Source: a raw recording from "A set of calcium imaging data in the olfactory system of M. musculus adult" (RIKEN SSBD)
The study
In vivo two-photon GCaMP imaging of the adult mouse olfactory system (sensory neurons, their axon terminals, mitral/tufted cells), comparing activity during nasal airflow and during odors at several dilutions.

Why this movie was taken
It is one of many odor trials, not chosen for what it shows. The mouse is living and tracheotomized, with artificial sniffing, one cycle per 0.6 s (inferred). GCaMP3 reports calcium in mitral/tufted cells, inferred to be dendrites in glomeruli. The odor, octylamine 1:100 (inferred from a file label), lasts 12 s; onset at about 55 s (so end near 67 s) is inferred, not recorded. Both panels show the same 262 x 24 µm strip, 0.66 µm per pixel. Top: fluorescence in gray, lightly smoothed. Bottom: dF/F against the mean of 48-53 s, 4 µm blur: black no change, red +30%, yellow +80%, white +150% or more, blue -25%, cyan -50%. 310 frames, 0.090 s apart, each the mean of 3 scans, cover 48.0-75.9 s of an 81 s recording. Motion and bleaching are uncorrected and detector offset is not subtracted, so drift or focus shifts can mimic signal changes. No structures are labelled.

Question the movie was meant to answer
Does mitral/tufted calcium change around the odor period, and if so where, when and in which direction?

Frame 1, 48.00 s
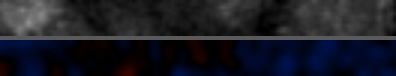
Mitral and tufted cells, the output neurons of the olfactory bulb, are at rest here, before the inferred odor onset. In the mouse, each glomerulus collects axons from sensory neurons that share one odorant receptor. These axons release glutamate onto the dendritic tufts of mitral/tufted cells, while local interneurons restrain both the axon terminals and the tufts. Depolarization lets calcium in through NMDA receptors and voltage-gated channels, and GCaMP3 brightens; a fall below resting fluorescence can mean that inhibition has silenced ongoing firing. Because the trachea bypasses the nose, artificial sniffing sets the nasal airflow. Airflow alone can drive some sensory neurons, which are also mechanosensitive, so the baseline need not be silent. Octylamine, an amine, will test which glomeruli are excited, suppressed or unaffected.

Labelled neuropil forms a bright patch about 35-40 µm across at one end of the strip and broader, dimmer patches elsewhere, separated by darker gaps. These are probably parts of several glomeruli, with the gaps less labelled tissue or vessels. Calcium sits near its reference level: dF/F is mostly close to zero, with small scattered rises and a weak, broad dip toward the other end. One 0.09 s sample cannot separate sniff-linked fluctuation from noise or slight focus shift.

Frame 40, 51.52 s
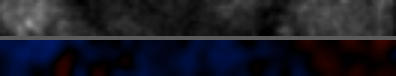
The mitral/tufted cells remain in their baseline state, with no sustained calcium change before the inferred odor onset, but their field already pulses gently with the artificial sniff. The middle neuropil rises and falls by about 3-5% every 0.6 s. The tufts in the bright patch share part of that rhythm and add larger, irregular swings of their own: they dip to about -10% near 49.6 s, rise to about +9% at 49.9 s, dip again by 50.35 s, touch reference at 51.2 s and are near -6% at 51.5 s. Neuropil at the opposite end shows no clear sniff rhythm; it only drifts from about -4% to slightly above reference, so the dip noted at 48 s was not lasting suppression.

The regular pacing fits sensory axons driven by airflow alone, since many are mechanosensitive, although sniff-linked tissue or blood-volume pulsation could add to so small a signal. The absence of the rhythm at the far end argues against movement or light changes shared by the whole strip. An odor response should outgrow these swings and stay confined to particular glomerular patches.

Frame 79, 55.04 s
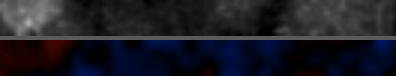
The mitral/tufted tufts in the bright patch keep fluctuating as a unit, with no recognizable odor response by the inferred onset. Two sniff-paced highs stand out: calcium rises to about +14% near 51.8 s and about +24% at 52.4 s, the largest baseline swing so far. It then falls to about -12% by 53.9 s and returns to about +3% at 55.0 s. Other neuropil stays within about 6% of reference throughout, so photon noise or a shift of the whole field explains these swings poorly, though local focus change remains possible.

Tufts of one glomerulus share sensory input and are electrically coupled, so joint fluctuation would be expected if this patch is one glomerulus. The swings probably combine a sniff rhythm with changes from cycle to cycle: a burst of stronger airflow-driven or spontaneous firing, then a lull through weaker input or stronger local inhibition. The middle keeps its small 0.6 s pulse while the far neuropil stays almost flat. The latest patch rise is within baseline range.

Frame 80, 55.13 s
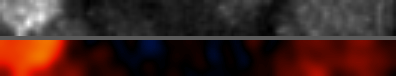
Mitral/tufted tufts in the bright patch are now strongly excited: within one 0.09 s sample their calcium signal jumps from slightly above reference to roughly +40-50%, about twice the largest baseline swing. Neuropil at the opposite end rises too, more weakly and unevenly, to about +12% on average and about +20% at most, while the tissue between only returns to near reference. The rise is therefore selective, as expected if glomeruli with different receptors receive unequal drive.

GCaMP3 is not a fast indicator, so such a steep step probably means that many tufts depolarized nearly together. The likely cause is sensory axons releasing glutamate in synchrony as a sniff carries octylamine to the epithelium. The timing fits the inferred odor onset, but that onset was not recorded and cannot confirm the cause. The patch keeps its shape and place, arguing against lateral drift; a focus jump is less likely but not excluded until the signal persists.

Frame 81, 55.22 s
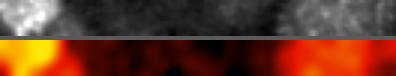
Mitral/tufted excitation is still building and now clearly involves both ends of the strip. Tufts in the bright patch climb from about +40-50% to about +70-75%, a slightly smaller step than the one before, while the opposite neuropil roughly triples its weak rise, to about +40% across most of its width. Dimmer neuropil beside the bright patch reaches about +20%, and up to +40% nearest the patch, whereas the middle stays within about 10% of reference.

The bright patch therefore leads and the far neuropil follows by about one sample. If they are separate glomeruli, the lead probably reflects receptors more sensitive to octylamine, whose sensory axons recruit the tufts sooner. Continued glutamate input and GCaMP3's slow binding could both prolong the climb. The flanking rise may be other dendrites or scattered light and blur from the bright patch. Growth over two samples, with a quiet middle and unchanged borders, makes a single focus jump less likely.

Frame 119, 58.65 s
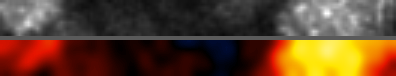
The two responding groups of mitral/tufted tufts now pulse with each sniff while they separate in time: the bright patch adapts quickly, the far group more slowly. Patch calcium rises and falls by about 20-40 points every 0.6 s, first peaking near +88% at 55.4 s and highest, near +94%, at 55.9 s. Averaged over a sniff it fades from about +80% to +60% by 57 s and +35% by 58.65 s, itself a low of the cycle at about +21%. The far tufts overtake by 55.5 s, reach about +118% at 56.1 s and average about +83% at 58.65 s. The early lead therefore did not predict the larger relative response.

Each pulse probably marks renewed glutamate release as a sniff brings odor. Far highs trail patch highs by 0.14-0.18 s, as expected if receptors differ in sensitivity or interneurons delay one group. The far group had no such rhythm at rest, which argues against movement as its main source. Since both decline at different rates while odor should still be flowing, failing delivery explains this poorly; sensory adaptation or presynaptic inhibition is more likely.

A small area of middle neuropil dips to about -5% in the lows of its cycle, as it did at rest, so this is not yet suppression.

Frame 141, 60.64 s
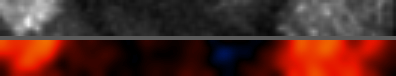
Mitral/tufted tufts in the far neuropil now lose much of their strong excitation, while those in the bright patch stop declining. Averaged over each sniff, far calcium falls from about +83% to about +45% in 2 s, fading at the outer edge while a small core stays highest; the +35% at 60.64 s is a low of its cycle.

The patch still pulses between about +13-20% and +33-41%, and its sniff average holds near +25-30%, so a general loss of odor delivery fits poorly. The far decline outlasts GCaMP3's usual decay, suggesting that sensory drive tapers rather than stops. Sensory adaptation or presynaptic inhibition is probable. The far highs now trail the patch highs by about 0.23 s, so the two groups are moving toward opposite phases, perhaps because weakening input takes longer to bring the far tufts to threshold.

The small mid-strip area keeps its sniff rhythm, in step with the patch, but its average slips from near zero to about -3%. Slight lateral inhibition or withdrawal of sensory input could cause this, as could slow optical change; it is still within the range of the resting pulse.

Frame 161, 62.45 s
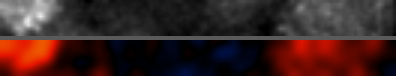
Mitral/tufted tufts in the two excited regions now pulse nearly in alternation as the far response keeps weakening. Far calcium is high near 61.0, 61.6 and 62.2 s, with peaks slipping from about +45% to +33%, and lower between them, ending near +17%. The bright patch is high when the far region is low, swinging between about +15% and +35-38% with only a slow decline.

The 0.6 s spacing matches the inferred sniff cycle, so each sniff probably renews glutamate release. The far highs now trail by about 0.27 s, longer than early in the odor, so the alternation has grown out of a progressive delay rather than appearing suddenly. Adaptation may slow the recruitment of the far sensory neurons, or local inhibition may hold their tufts back for longer in each cycle. Sniff-locked tilt or focus change could add to it, but it should also have modulated the far tufts at rest, and did not.

The mid-strip pulse continues in step with the patch. Its lowest area now averages about -5%, a weak but growing fall below rest that lateral inhibition or reduced sensory drive could produce.

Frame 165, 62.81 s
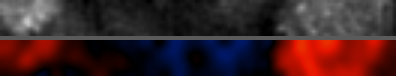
Mitral/tufted excitation passes from the bright-patch tufts to the far tufts within what is probably one sniff. Bright-patch calcium peaks near +34% at 62.54 s, then drops to about +13% by 62.81 s. Far tufts stay near +16-19% until 62.63 s, then climb to about +27%. This far rise comes about 0.6 s after the one at 62.2 s, strengthening the case for sniff-paced input that reaches the two groups roughly half a cycle apart.

The bright patch loses more than half its signal in under 0.3 s. That is quick but within reach of GCaMP3, whose transients in beating heart cells decay in about 0.22-0.25 s (PMC4630588), so a pause in glutamate release with local inhibition cutting firing could be enough. Fine puncta sharpen slightly in the far tufts; a small focus change may add to the swing, though active dendrites standing out from quieter neuropil would look the same.

The middle falls as the far tufts rise, with spots near -10% and an average near -3%. It is following its own sniff rhythm, in step with the patch and present before odor, around an average that has sunk slightly below rest.

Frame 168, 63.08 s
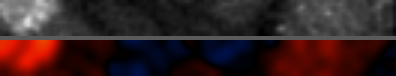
Mitral/tufted excitation swings back to the bright-patch tufts, completing what is probably one sniff cycle. Bright-patch calcium bottoms near +11% at 62.90 s, then climbs to about +24% by 63.08 s, about 0.55 s after its last peak. Far tufts weaken from about +26% at 62.81 s to +11%, below their earlier troughs, and their outer edge returns to reference. Continued waning of sensory drive in the far group could explain that lower trough.

The patch's rapid rise fits a new burst of glutamate release from sensory axons, and the far fall, by about half in 0.27 s, is a rate GCaMP3 can follow if firing largely stops between sniffs. Opposite swings at the two ends are also what sniff-locked tilt would produce, but the far tufts lacked this rhythm at rest, so movement is at most a minor contributor.

The mid-strip dips become weaker and patchier as the patch rises, the average returning to about -1%, with one spot slightly above reference. This is the upstroke of the same sniff rhythm; only the slow sag beneath it could be suppression.

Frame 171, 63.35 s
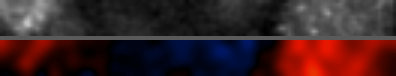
The mitral/tufted population swings again from bright-patch to far-tuft dominance, repeating the exchange seen about 0.55 s earlier. Bright-patch calcium holds near +23% until 63.17 s, eases to about +19%, then falls to about +9% in the last 0.09 s. Far tufts stay near +10%, begin rising by 63.26 s and reach about +25%, close to their previous peak, so their low trough did not mean that sensory drive had collapsed.

Glutamate release renewed by each sniff could explain the far rise. The patch's last step is steep, but it spans only about ten points, with sample noise of about two, and the whole fall takes 0.18 s, so a pause in firing seen through GCaMP3 remains a sufficient explanation. Far puncta blur slightly at 63.17 s and resharpen by 63.35 s, so a small sniff-locked focus change may add to the exchange.

Mid-strip dips again reach about -10% in places as the patch falls, with the average near -3%. Their return each cycle marks the sniff rhythm of the middle, not inhibition spreading afresh from the far tufts.

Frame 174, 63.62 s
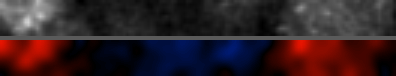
The mitral/tufted tufts complete another exchange, with excitation returning to the bright patch as the far tufts relax. Far calcium peaks near +26% at 63.44 s, about 0.6 s after its last peak, then falls to about +15% by 63.62 s. Bright-patch calcium bottoms near +7%, barely recovers by 63.53 s, then nearly doubles to about +16% in one sample. The far fall thus begins before most of the patch's rise, which fits two sniff-driven inputs at different phases better than a simple seesaw tilt. Slight softening of the far puncta as their signal falls leaves room for a small movement component.

Both groups stay above reference even in their troughs, perhaps because calcium and GCaMP3's decay carry over between sniffs, or because some input persists between them.

The mid-strip low spreads toward the bright patch, averaging about -5% at 63.44 s and -4% at 63.62 s, with spots near -10%. It now barely regains reference within a cycle, so a weak sustained suppression beneath the sniff rhythm becomes more credible; lateral inhibition, less sensory drive or slow optical change could cause it.

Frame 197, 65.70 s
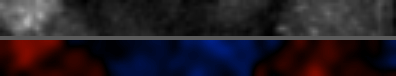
Mitral/tufted tufts keep alternating while both odor responses wane further, still before the inferred odor end. Far calcium is high near 64.0, 64.6 and 65.2 s, with highs shrinking from about +19% to +13% and lows from about +10% to zero, consistent with sensory adaptation or growing presynaptic inhibition. The bright patch peaks at about +23%, +19%, +18% and +14% on successive sniffs and falls close to reference at 64.6 and 65.25 s, so it is fading too. At 65.7 s the patch is falling and the far group rising, so both look modest.

The near-baseline troughs mean that little signal now carries over between sniffs. Far highs trail patch highs by about 0.3 s, half a cycle. Far puncta are somewhat crisper in the far highs, so a small focus change may contribute, but the far rhythm was absent at rest and appeared with the odor, so activity probably supplies most of it.

The mid-strip pulse, still in step with the patch, nearly regains reference at 64.3 s and sinks again after. Its sniff average is about -4%, and -8 to -9% in the lowest area, now clearly below the resting range.

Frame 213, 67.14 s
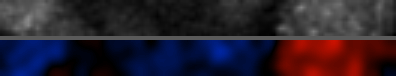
Mitral/tufted tufts in the bright patch lose the last of their odor response, while the far tufts begin to rise near the inferred odor end. Patch calcium last reaches about +10% at 66.15 s. About 0.6 s later, when the next sniff-linked high is due, it is only near reference, and by 67.14 s most of the patch sits about 10% below. Sensory drive has probably weakened below its resting level, or local inhibition now holds firing down.

Far tufts fall to reference at 66.15 s, rise to about +10% at 66.42 s, return to reference at 66.8 s and then reach about +17% across most of the region. This exceeds their 65.2 s high and interrupts their steady waning. A stronger sniff-driven input or an odor-off response is possible, but three samples within one sniff cannot settle which. Far puncta look crisper as the patch drops, so a small focus change may exaggerate both changes.

The mid-strip stays low, averaging about -5% with its lowest area near -8%, and lifts only briefly at 66.69 s with the sniff.

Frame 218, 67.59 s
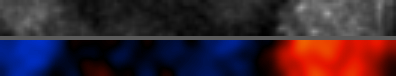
Mitral/tufted tufts in the far group are re-excited around the inferred odor end, while the bright-patch tufts sink further below rest. Far calcium holds at about +17% until 67.23 s, then climbs steadily to about +33%, with its brightest part above +40%, its highest sniff average since about 61.5 s. The rise spreads into the outer edge, which goes from about +5% to +15%. Bright-patch calcium deepens to about -15%, with no sniff-linked high around 67.3 s, where one would be due.

The far rise I left open at 67.14 s is therefore sustained, and its ramp of nearly 0.4 s is compatible with GCaMP3. Diffuse far neuropil brightens along with the puncta, so activity probably contributes more than refocusing, though slow tilt could also drive the two ends apart. An odor-off response is plausible: some mitral/tufted cells respond selectively to falling odor concentration (PMC6397952). Falling odor may relieve inhibition of the far group while the patch loses sensory drive or is inhibited. Neither mechanism is shown, and the odor end was not recorded.

Mid-strip calcium stays low, with its lowest area near -9%.

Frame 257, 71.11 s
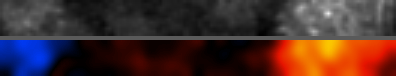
Mitral/tufted tufts in the far group mount a strong, sustained second excitation after the inferred odor end, while the bright-patch tufts stay suppressed. Far calcium climbs to about +65% by 68.8 s, with a core near +85%, holds there until about 70 s, then eases to about +50-55%. It still rises and falls with each sniff, by several points on either side. The plateau outlasts GCaMP3 decay, so drive probably continues. Besides an off response, clearing odor may let overdriven sensory neurons recover from depolarization block and fire again.

Bright-patch calcium falls to about -20% by 68.0 s, eases to about -12% near 70.3 s and is back near -17% at 71.1 s. Its sniff rhythm, clear even at rest, almost disappears. Persistent local inhibition could do this, but so could loss of airflow-driven glutamate: in other mice, suppressed mitral/tufted calcium was nearly always matched by suppressed glutamate input (PMC8059884).

The middle recovers from about -4% at 68 s to +4% by 70 s while pulsing with the sniff, as if an odor-linked restraint lifts. Far puncta stay sharp, leaving a lasting focus shift possible, though the opposite course of the patch and the recovering middle make it less likely.

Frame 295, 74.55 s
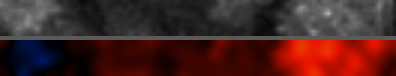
The far tufts now relax from their second excitation while still pulsing with each sniff, and suppression of the bright-patch tufts persists until it weakens abruptly. Averaged over a sniff, far calcium declines gradually from about +55% to +31%, and the brighter core largely merges with its surroundings. This lasts well beyond GCaMP3's decay, so drive probably tapers as odor clears or sensory neurons recover. The main far puncta stay recognizable throughout and are distinct again at 74.55 s even as the diffuse signal falls, which weakens the lasting focus shift I left open at 71.11 s.

Bright-patch calcium stays mostly between -12% and -19% until 74.3 s, with almost no sniff rhythm, then rises to about -4% within 0.3 s. Airflow-driven or spontaneous input may be escaping the suppression, but the rise is too recent to separate recovery from a single burst, and local movement is not excluded.

The middle keeps its resting sniff rhythm around an average of about +4 to +5%, and 74.55 s is one of its highs, at about +7%. Release from inhibition could raise it slightly, but slow drift could produce so weak a change.

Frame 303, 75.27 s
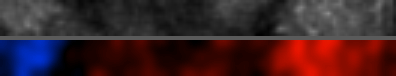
The bright-patch tufts return to suppression, so the lift at 74.55 s was transient rather than the start of recovery. Patch calcium slides from about -4% to about -12% by 75.0 s and -14% by 75.27 s, with no clear sniff-linked high around 75.15 s, where one would be due. The decline takes roughly 0.6 s, which GCaMP3 could follow. The tufts probably fired briefly, perhaps on one sniff's airflow-driven input, before weak sensory drive or persistent local inhibition silenced them again.

Far tufts remain excited and complete one sniff cycle: calcium dips to about +24%, rises to +36% by 75.00 s, then falls to about +23%. The patch does not rise as the far group falls, which fits a simple seesaw tilt poorly here. Far puncta soften slightly with that fall, so a small movement component is possible.

The middle stays about 5% above reference and pulses with the sniff, with no renewed mid-strip suppression.

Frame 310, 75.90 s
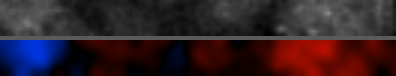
The far tufts pulse once more and then fall to their lowest level since their second excitation built up, while the bright-patch tufts stay suppressed. Far calcium climbs from about +23% to +33% by 75.54 s, then drops to about +18% by 75.81 s and stays there. This high follows the 75.00 s one by roughly a sniff, so airflow probably still modulates their input. The drop, by nearly half in about 0.3 s, is one GCaMP3 can follow if firing pauses; the puncta dim with it, and a small movement may add. One trough cannot show that the second response is ending.

Patch calcium holds near -14 to -18% throughout, without the opposite swing a seesaw tilt predicts. Its tufts are probably kept quiet by reduced sensory drive or inhibition, about 9 s after the inferred odor end, though slow drift is not excluded. A small mid-strip spot dips weakly again, too faintly to establish renewed suppression.

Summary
Mitral/tufted tufts receive glutamate from sensory axons inside glomeruli, and local interneurons restrain both; GCaMP3 reports the resulting calcium. From 48 to 55.0 s the bright patch fluctuated around rest, and it and the middle carried a small 0.6 s sniff rhythm that the far tufts lacked. At 55.13 s the patch jumped to about +40-50%, and the far tufts followed within about 0.1 s. They peaked near +94% (55.9 s) and +118% (56.1 s), both pulsing with each sniff. Averaged over a sniff, the patch faded to about +35% by 58.65 s while the far group was still near +83%; then the far group waned too. Far pulses trailed patch pulses by about 0.15 s early and 0.3 s by 65 s, so the two came to alternate. Around the inferred odor end they parted: the patch fell below rest by 67.1 s, lost most of its sniff rhythm and stayed mostly near -12 to -20%, while the far group rose again to about +65% by 68.8 s and declined to about +17% by 75.90 s. The middle sank slowly to about -5% (-8% at its lowest area) by 66-67 s and recovered to about +4% by 70 s.

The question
Largely yes. Calcium clearly rises at both ends of the strip close to the inferred onset: 55.04 s is near reference, 55.13 and 55.22 s show the climb, and 58.65 s shows the two groups already differing. Around the inferred end the directions split: at 67.59 s the patch is below rest while the far group is rising, and at 75.90 s both differences remain. Three other octylamine trials of this field repeat the whole sequence: patch first by one sample, far peaks of +115-121%, patch near -17 to -20% and far rebound of about +53-68% at 69 s, and the same weak mid-strip sag and recovery. The patch is about equally bright before each trial, so it recovers in between. Coincidental drift therefore explains neither the late suppression nor the mid-strip sag. Without a blank trial, recorded odor timing or a reference dye, the trials cannot prove that octylamine itself, rather than valve or airflow changes, is the cause, or exclude blood-volume effects in the weak mid-strip signal.

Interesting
1. Far tufts show a second excitation after the inferred odor end (67.59-71.11 s), again in every trial. It could be an off response, release from inhibition, or sensory neurons recovering from depolarization block. The rise is secure, its cause is not. Test: record odor with a photoionization detector, vary duration and concentration, and image the sensory axon terminals in the same glomeruli.

2. Bright-patch tufts go from excitation to lasting suppression, still present at 75.90 s, and their resting sniff rhythm nearly vanishes. Loss of airflow-driven sensory input or inhibition could explain it; in other mice such suppression usually came with reduced glutamate input (PMC8059884). I am fairly confident it is neural. Test: image glutamate and calcium together with blank trials and longer recording, then block GABA receptors locally.

3. The delay between patch and far pulses doubles during the odor, in all four trials, turning a lag into alternation. Adaptation may slow recruitment of the far sensory neurons, or inhibition may hold their tufts back. The far rhythm is absent at rest and the falls are within GCaMP3's reach, so I am fairly confident it is mostly neural, with a small focus contribution possible. Test: record airflow, vary sniff rate, and average by phase with motion correction and a reference fluorophore.

